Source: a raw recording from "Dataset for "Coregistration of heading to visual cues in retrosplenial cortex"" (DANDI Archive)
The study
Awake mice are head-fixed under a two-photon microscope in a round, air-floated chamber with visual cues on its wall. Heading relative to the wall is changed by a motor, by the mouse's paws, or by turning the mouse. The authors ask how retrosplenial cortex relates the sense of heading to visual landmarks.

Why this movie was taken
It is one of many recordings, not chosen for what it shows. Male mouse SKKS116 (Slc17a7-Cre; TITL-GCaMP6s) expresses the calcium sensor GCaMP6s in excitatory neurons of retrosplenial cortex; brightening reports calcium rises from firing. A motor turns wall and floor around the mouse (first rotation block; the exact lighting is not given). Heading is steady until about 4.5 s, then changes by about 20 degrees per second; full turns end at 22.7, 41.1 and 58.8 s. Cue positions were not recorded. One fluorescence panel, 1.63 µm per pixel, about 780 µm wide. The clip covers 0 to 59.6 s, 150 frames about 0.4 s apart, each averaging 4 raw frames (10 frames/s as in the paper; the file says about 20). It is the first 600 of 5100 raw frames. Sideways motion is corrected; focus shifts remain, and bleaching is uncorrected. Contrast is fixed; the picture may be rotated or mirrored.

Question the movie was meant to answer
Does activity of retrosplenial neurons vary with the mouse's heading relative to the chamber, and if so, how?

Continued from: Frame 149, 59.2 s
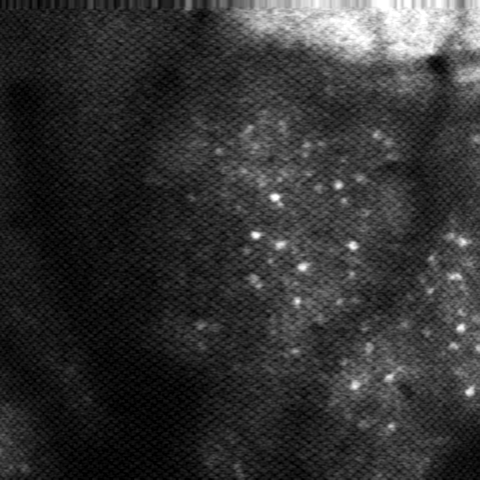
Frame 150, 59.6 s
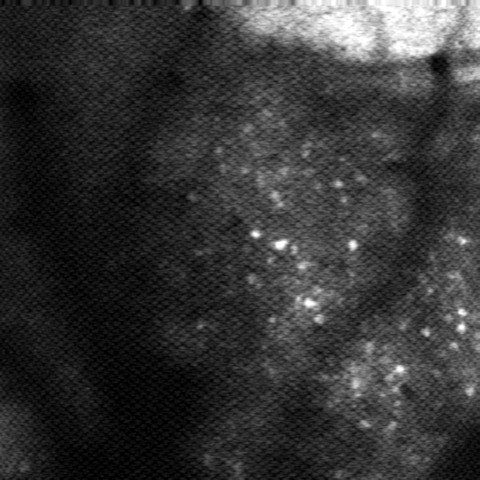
The excitatory neurons in view mostly change because the tissue moves through the focal plane, not because the firing set reorganises. Heading advances only about 8 degrees, to about 16 degrees of the fourth turn, yet a strong mid-field cell nearest the bright edge loses about half its brightness, too fast for GCaMP6s to decay. Lower in mid-field, one soma gives way to another about 20 µm away, and a similar exchange occurs across the large vessel, while the sideways correction relaxes. Neighbouring somata at slightly different depths probably swap in and out of focus.

Two mid-field cells and one between them and the vessel stay bright through this shift. The last is probably the cell that strengthened from 58.0 s, so its sustained firing remains plausible.

The field is again rich in bright cells and its glow is about as high as at 5.2 s, near this same heading, although the passage at 22.8 s was dim. Chamber motion is not starting now, so onset alone cannot explain it; arousal, a cue or the displaced brain could. Overall, a few cells loosely follow heading across three turns, but this movie cannot separate heading, cues and rotation-locked movement.

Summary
Retrosplenial excitatory neurons combine visual and internal heading signals; GCaMP6s turns their firing into brightening that outlasts the spikes. While heading was steady, few cells were visible (0.0 s) and scattered spots came and went. Soon after rotation began (5.2 s), glow rose by about a third and the number of bright cells roughly doubled, then climbed further to a peak near 8 s and subsided toward rest by about 14 s: a shared population response to motion onset, visual motion or arousal, with a small brain shift possibly adding to it. Within and after it, cells peaked at different times: a tight mid-field cluster at 5.6-6.8 s, cells across the large vessel at 6-10.8 s, then varying overlapping sets. Bright cells became most numerous near 40-100 and 300-350 degrees of each turn. One deep cell across the vessel peaked at about 45-90 degrees every time (6.4-8.8, 25.6-27.2, 43.2-45.6 s). Others did not follow heading: the small group near the bright edge was dim for most of the first turn, then held one bright cell from 31.6 to about 55 s. Many abrupt swaps, especially at 37.6 s and after 55.6 s, were too fast for GCaMP6s decay and probably reflect tissue moving through focus.

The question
Partly. Activity probably varies with heading in a few neurons, on top of a population response to rotation onset. Across the visible cells, activity at matching headings resembled itself between turns slightly more than chance alignment would give, and about half a dozen cells repeated well on all three. The deep cell across the vessel is the best case; it also brightened near 285-340 degrees on the first and third turns, so its tuning would not be single-peaked. Against strict tuning, one small-group cell stayed bright for more than a full turn, one pair cell faded by about 33 s but stayed bright to 53.6 s on the next turn, and the starting heading looked different at 0.0, 22.8 and 59.6 s. The brain was also displaced sideways near the headings where recruitment repeated (20.4-21.6, 26.0-27.2, 44.4-45.6, 55.6-59.6 s). Three turns, shifting focus and unrecorded cues cannot separate heading, cues and rotation-locked movement.

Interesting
1. Adjacent neurons changed independently. In the mid-field pair, one cell faded over 21.6-29.2 s while the other stayed bright; the second rose alone at 42.4-43.2 s, and the first faded alone at 46.4-50 s. Neighbours may receive different inputs or inhibit each other indirectly. Moderately sure; depth shifts could mimic it. Test by volumetric imaging with a calcium-independent structural marker, then compare pair correlations with distance.

2. The whole population brightened as rotation began and adapted over about 8 s (5.2-14 s). Visual motion alone can drive retrosplenial cells in still, head-fixed mice (PMC8823706), and arousal could add to it. Moderate confidence that much of it is neural, because some cells did not brighten and the vessel outline did not sharpen; the cause is open. Test with repeated stop-start trials, darkness, and pupil and paw tracking.

3. Broad recruitment recurred near 40-100 and 300-350 degrees, often with sideways brain displacement in the same direction, though the peak near 8 s on the first turn came with little. A salient cue could excite cells and neuropil together, or the chamber could displace the brain at fixed phases. I favour displacement for the later bursts, weakly. Test by moving the cues relative to the motor, reversing rotation and tracking depth with a structural marker.

